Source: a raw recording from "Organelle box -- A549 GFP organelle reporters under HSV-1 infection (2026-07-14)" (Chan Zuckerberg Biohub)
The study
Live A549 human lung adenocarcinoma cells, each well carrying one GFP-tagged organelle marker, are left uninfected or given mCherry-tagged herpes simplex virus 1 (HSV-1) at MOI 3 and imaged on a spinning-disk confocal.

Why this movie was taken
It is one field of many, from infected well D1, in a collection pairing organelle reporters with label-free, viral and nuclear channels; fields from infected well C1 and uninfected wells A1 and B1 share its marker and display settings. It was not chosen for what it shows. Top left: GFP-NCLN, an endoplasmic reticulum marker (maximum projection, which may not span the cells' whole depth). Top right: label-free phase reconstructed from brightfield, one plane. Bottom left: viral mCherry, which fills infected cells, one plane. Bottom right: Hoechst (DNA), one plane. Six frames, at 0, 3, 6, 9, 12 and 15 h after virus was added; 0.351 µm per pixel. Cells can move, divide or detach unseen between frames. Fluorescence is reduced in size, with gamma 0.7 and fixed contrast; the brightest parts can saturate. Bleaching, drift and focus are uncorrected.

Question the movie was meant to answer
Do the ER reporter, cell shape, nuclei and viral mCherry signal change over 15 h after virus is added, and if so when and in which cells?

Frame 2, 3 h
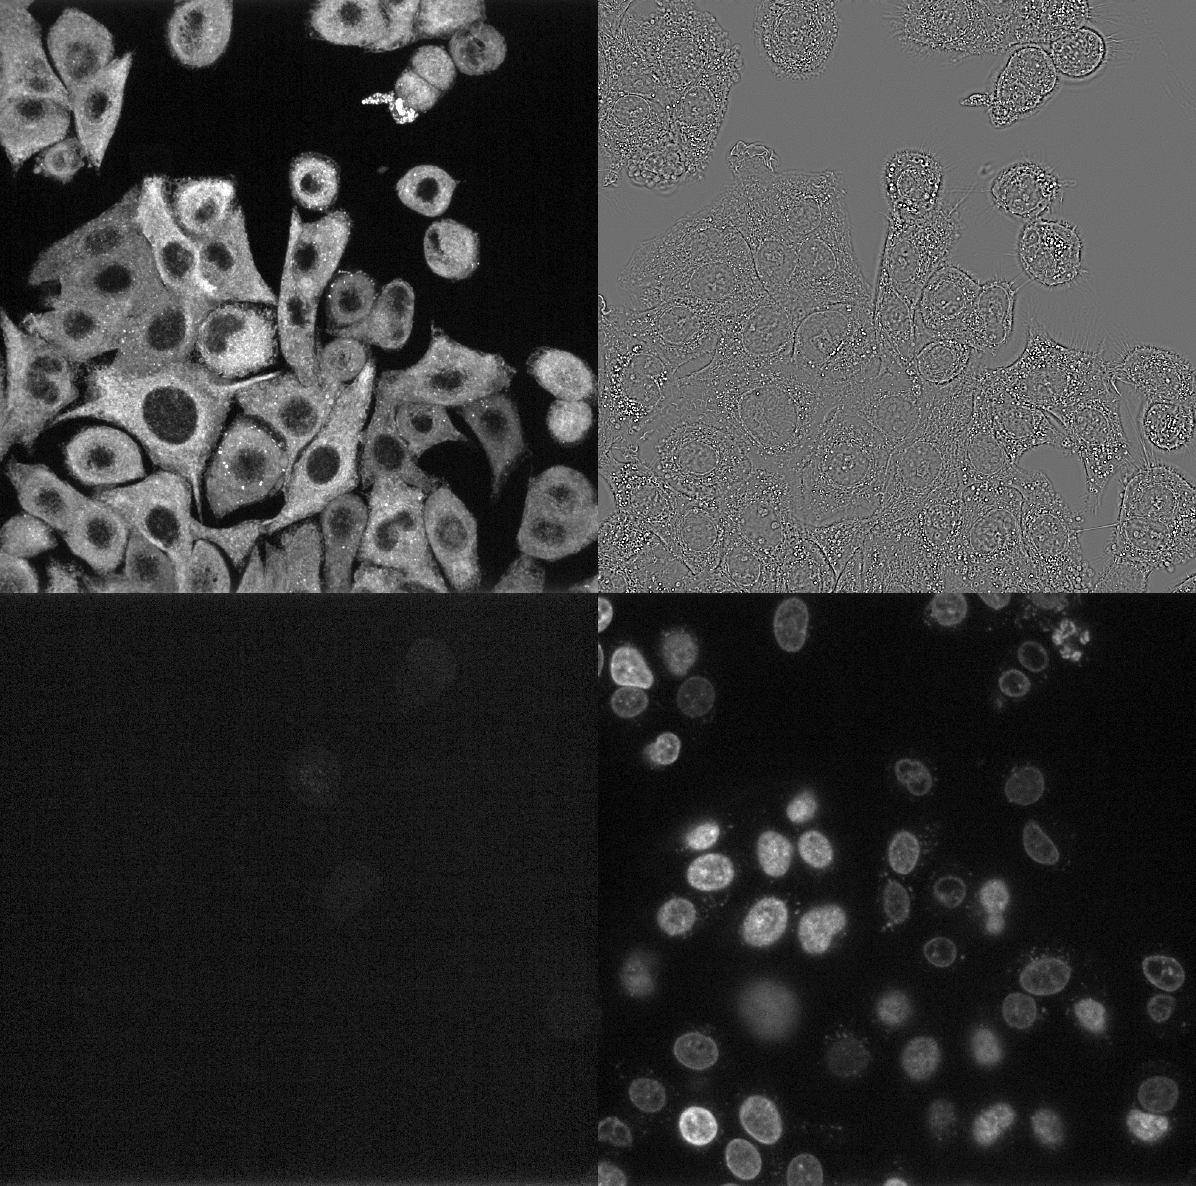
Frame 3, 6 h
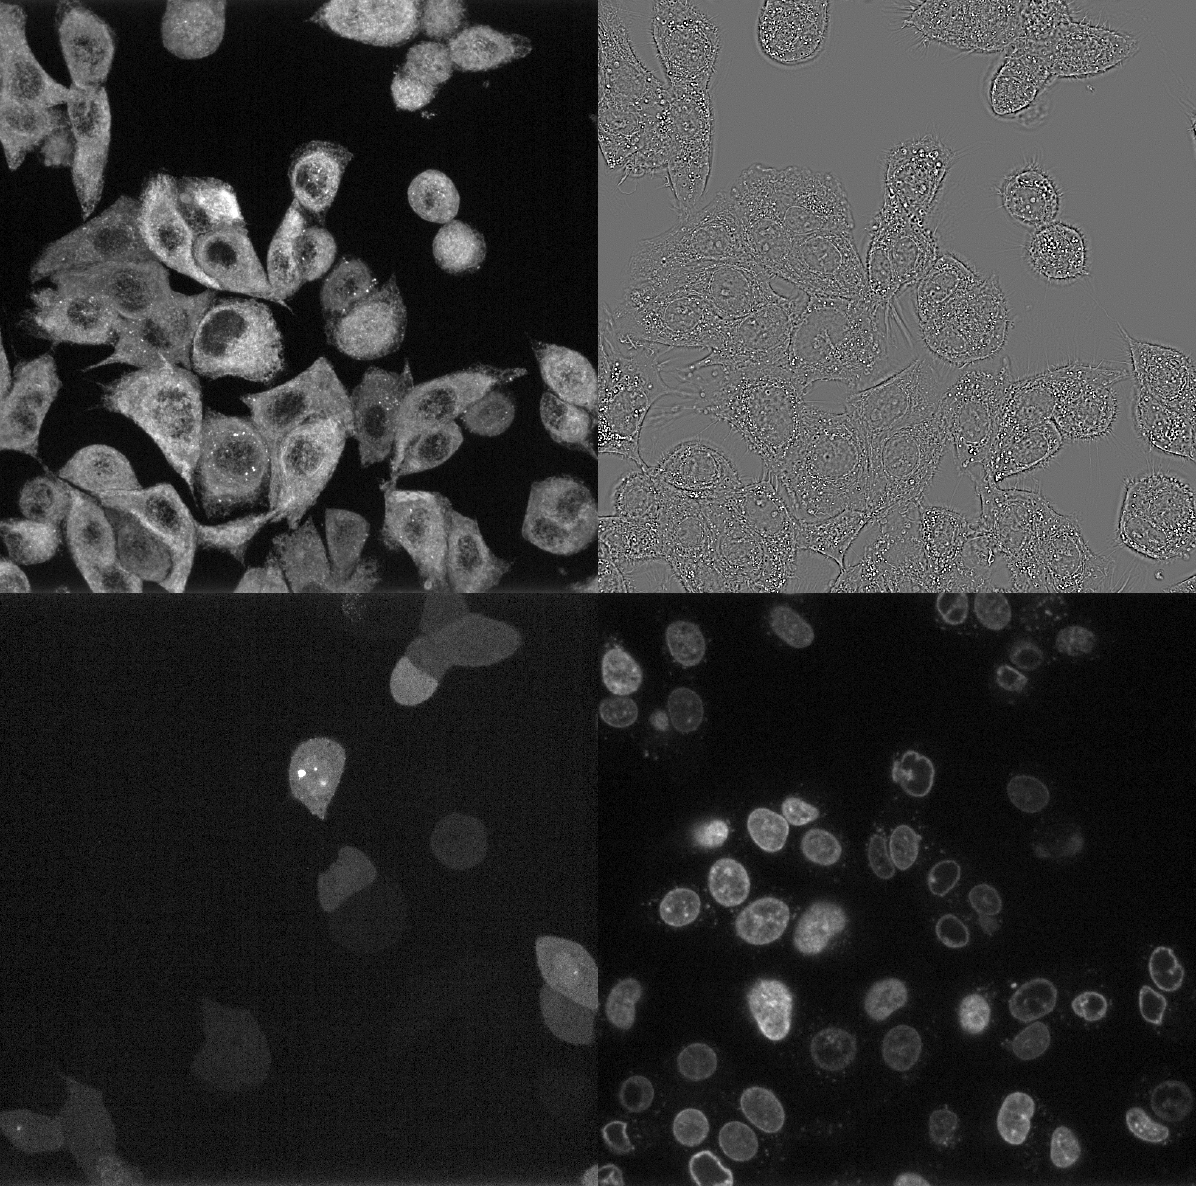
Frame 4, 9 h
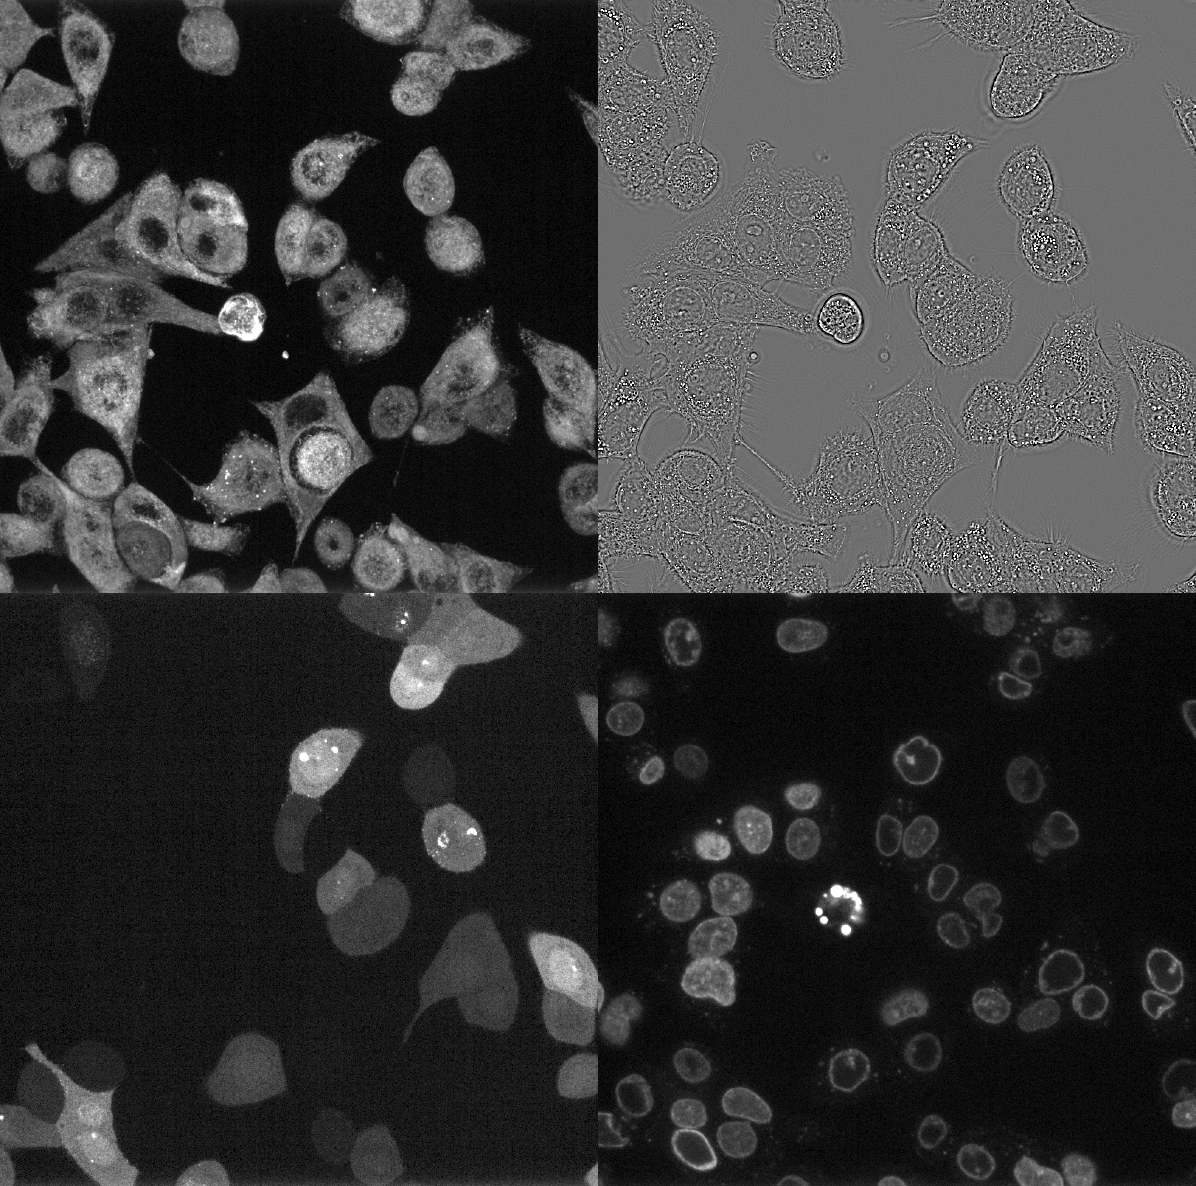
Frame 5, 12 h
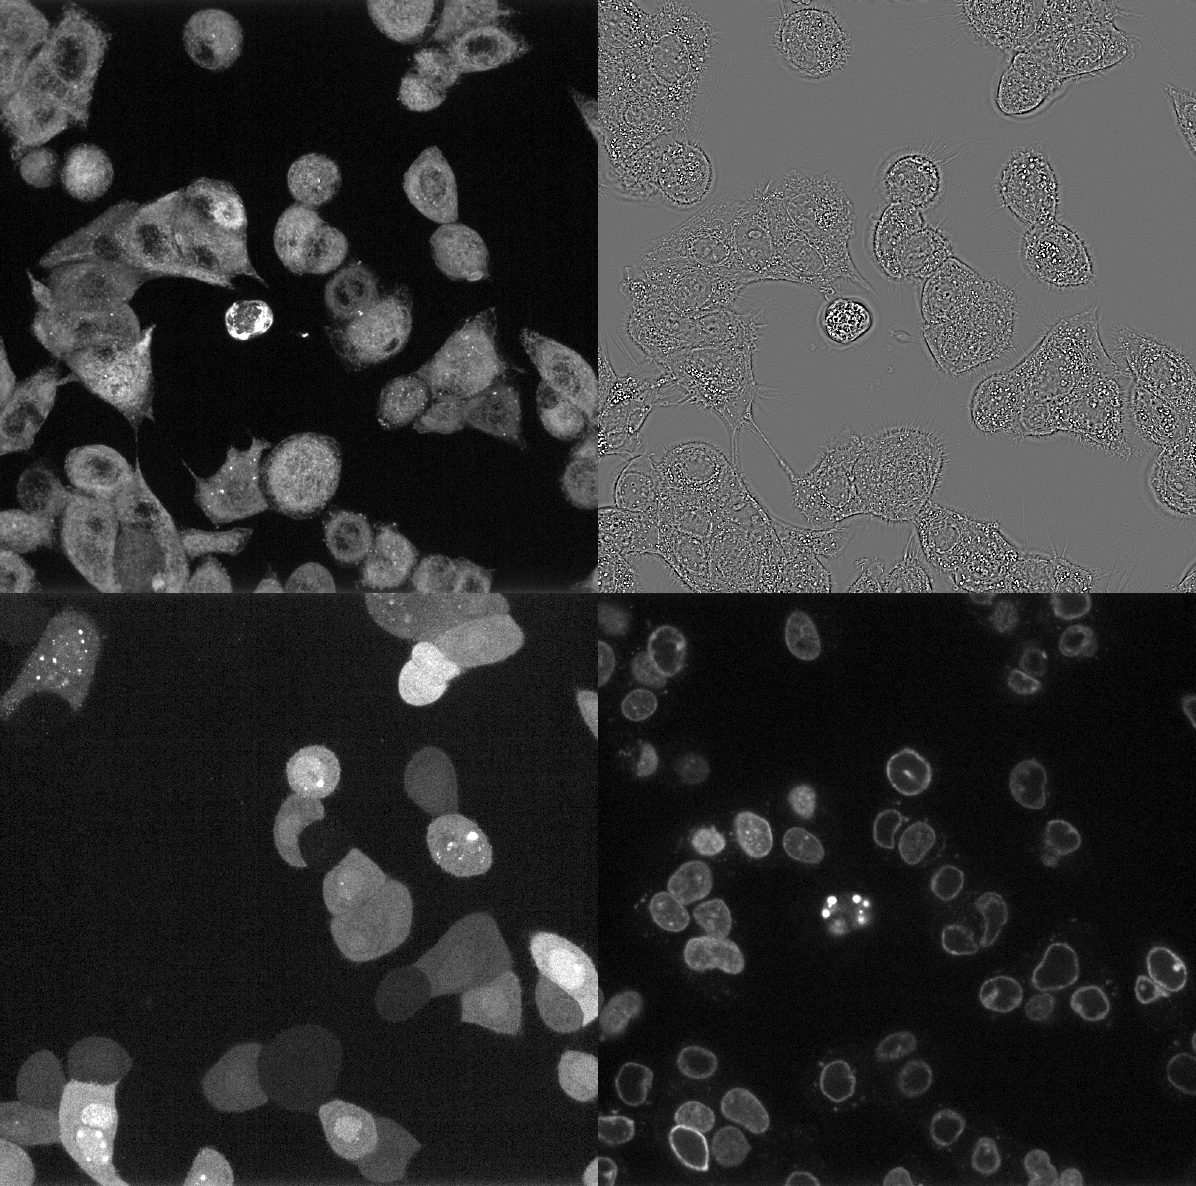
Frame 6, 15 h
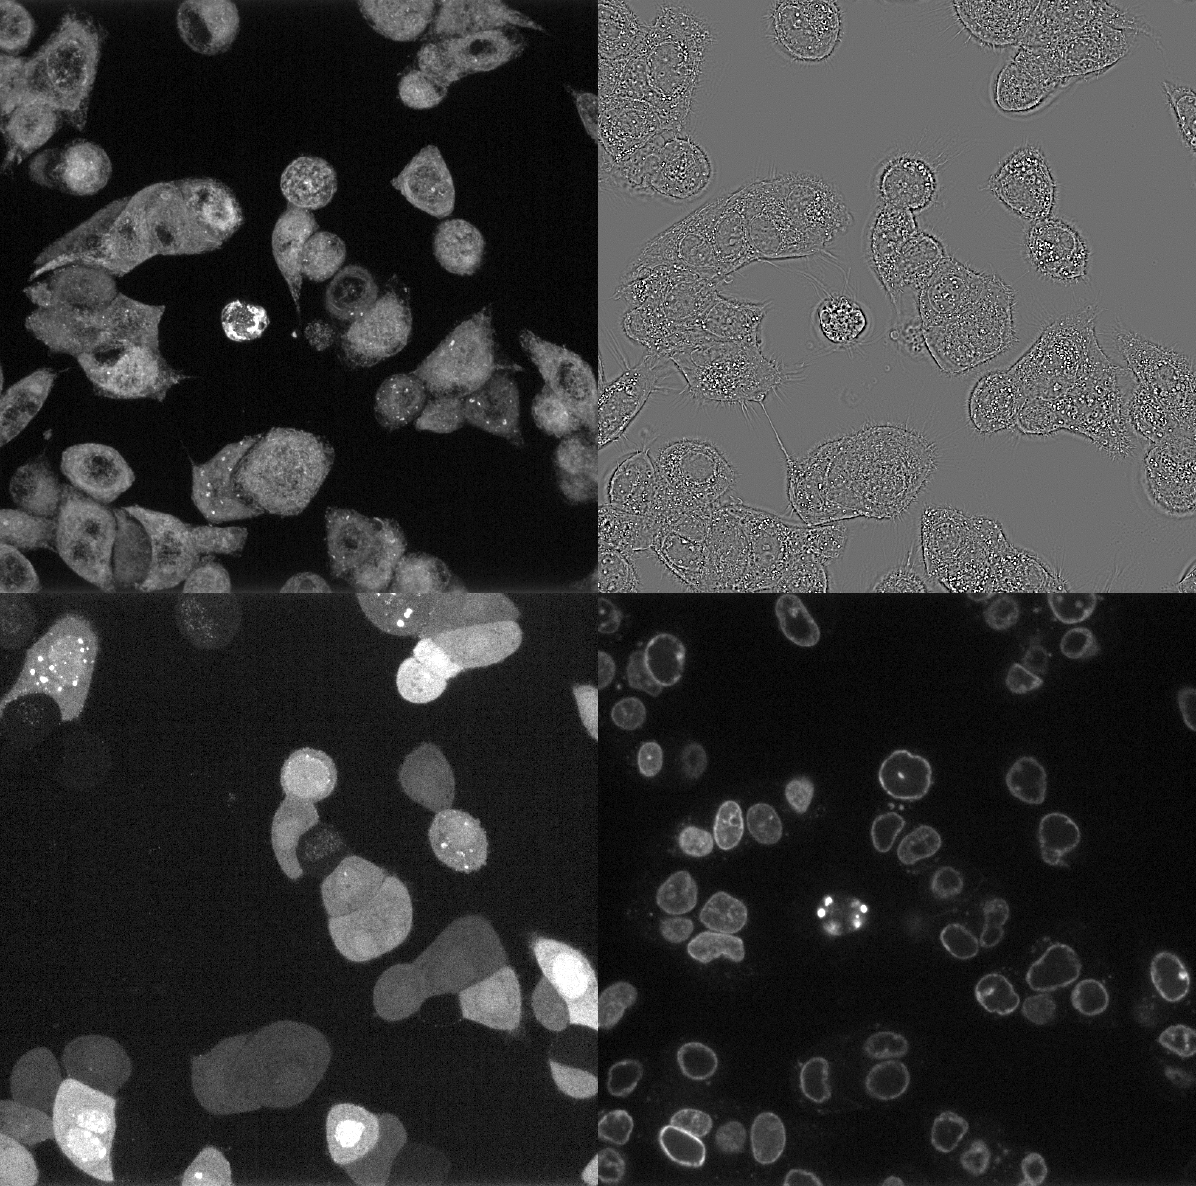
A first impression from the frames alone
A cell-in-cell-like pair becomes a binucleate round cell with even mCherry within 3 h. Frames: at 9 h a compact NCLN-bright sphere sits inside the outline of a spread cell that keeps its own nucleus. At 12 h there is one large round outline with two nuclei, and faint mCherry fills it evenly. Known: some HSV-1 strains or glycoprotein variants cause fusion, and epithelial tumour cells can form cell-in-cell structures. Inference: an infected rounded cell may enter or fuse with a neighbour, passing viral products without free virus. Overlap in the projection remains possible.

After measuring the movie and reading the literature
Infected cell appears to merge with its neighbour
In one pair of lung cancer cells, a rounded, faintly herpes-infected cell lying within a neighbour's outline at 9 hours was followed at 12 hours by one round outline with two nuclei and near-even viral red signal, most simply explained by the two cells merging, although no membrane was imaged.

What cannot be tested comes first. There is no membrane marker, the GFP is a projection, and the critical change falls in a 3 h gap. An mCherry boundary scan also failed as a discriminator: a known border between two cells of matched brightness gave a dip to only 0.91, against 0.84-0.85 in the pair and 0.93 within cytoplasm. Fusion is therefore inferred.

The first reader's observation stands for one pair. Two A549 cells with separate nuclei and different ER-reporter brightness can be followed from 0 h. At 9 h one is a compact ball within the other's outline, edged by an ER-poor crescent. At 12 and 15 h there is one round outline with one ER mass and two nuclei in one focal plane.

At 9 h the ball was faintly infected (38.9±0.3) and the host nearly at background (32.6±0.2 against 31-32). At 12 h both nuclei read 39.9 and 40.4 above background; at 15 h 106.8 and 112.5, a small real difference. The host nucleus became ring-like after the ball's. An infected cell fusing with a barely infected neighbour explains all this simply, and I give it about 68%. Equal mCherry alone is weak evidence: an initial test made the pair unique among 145, but with touching nuclei separated, 15 of 250 pairs were as close.

A second clear fusion-like case occurs in D_1_1: a faintly infected small cell and an uninfected large one at 9 h become one two-nucleus cell at 12 h, 123.9 and 121.4, with nuclei in different states. That makes two clear cases in four infected fields, both from one well, so not independent. None was noticed in two uninfected fields, without blinding or a mixing dye; a viral cause is likely from known biology but untested here.

The cell-in-cell part is the weakest. A projection can make a stacked cell look enclosed. The second case began side by side, and a cell pocketed in an infected neighbour in C_1_8 kept its own mCherry level for nine hours. Passage of virus without release is not shown; at MOI 3 the host may have met free virus.

HSV-1 fusion is known, rare in ordinary infection and strong with syncytial variants, one favouring uninfected neighbours (PMC5962101). Fusion and entosis are reported as alternatives in uninfected cells (PMC5101832). What remains new is a possible enclosed start, in one pair. The archive's GFP and phase z-stacks at 9 and 12 h are the cheapest next test.

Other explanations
1. Two tightly apposed or stacked cells with matching mCherry (about 20%). For: near-equal pairs are not rare (29 of 250 below 0.2 log2); a known border with matched levels leaves almost no mCherry mark; a touching pair at the right of the main field looked equal at 9 h and then separated. Against: match at two times after A rose from about +1-2; shared outline; one ER mass; coplanar nuclei.
2. Stable cell-in-cell without fusion (about 7%). Against: in C_1_8 a pocketed cell keeps a large step from 9 to 18 h (inner 34-101, host 191-536 raw). This comparison works only while the two levels differ.
3. Identity swapped in the 3 h gap (about 3%). Nuclear shape and order argue against.
4. Failed division or old binucleate cell (about 2%). Two separate cells from 0 h argue against.
5. Fusion unrelated to virus: a cause within the fusion reading, not tested; spontaneous fusion was not counted in controls, which do contain binucleate cells.

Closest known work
PMC5962101 (opened, passages read), the nearest: HSV-1 cell fusion. Same: fusion by HSV-1, and a gB syncytial mutant said to prefer adjacent uninfected cells. Differs: mainly Vero cells, fixed samples, syncytia counted as three or more nuclei, no engulfed partner; it says fusion is rare in HSV-1 infections. What is left as new is only a live two-cell case in A549 that may start from an enclosed position.
PMC5101832 (opened, passages read): uninfected stem-cell co-cultures either fuse or undergo entosis. Same: both outcomes in one culture. Differs: no virus; separate outcomes, not a sequence.
PMC9102690 (opened, word search only): entosis review, no match for virus, viral, cell fusion or A549.
PMC10892784 (not opened, abstract opening): fusion by gB of a hyperfusogenic HSV-1 strain.
PMC5505699 (not opened, abstract opening): entosis during mitosis in adherent epithelial cells, no virus.
No paper on HSV-1 with cell-in-cell structures surfaced in the searches.

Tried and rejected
Left neighbour also fused: rejected, no loss of its signal and a border persists. Fusion at right of main field: rejected, mCherry separates by 12 h. First host mask (40.3 against sphere 38.9) went against the reading; it included bright neighbours, and the cleaned mask gave 32.6. Uniqueness of the equal pair: withdrawn. Absence of an mCherry dip as proof of fusion: withdrawn.
Raw-data effects: the GFP maximum projection could make a cell above or below another look enclosed at 9 h, and could hide a boundary at 12-15 h. It could not produce the mCherry or Hoechst results, which are single planes, though one plane can miss a membrane elsewhere. The 3 h interval hides the event. Fixed display and gamma are the same for both cells, and mCherry in this pair is far from saturation.

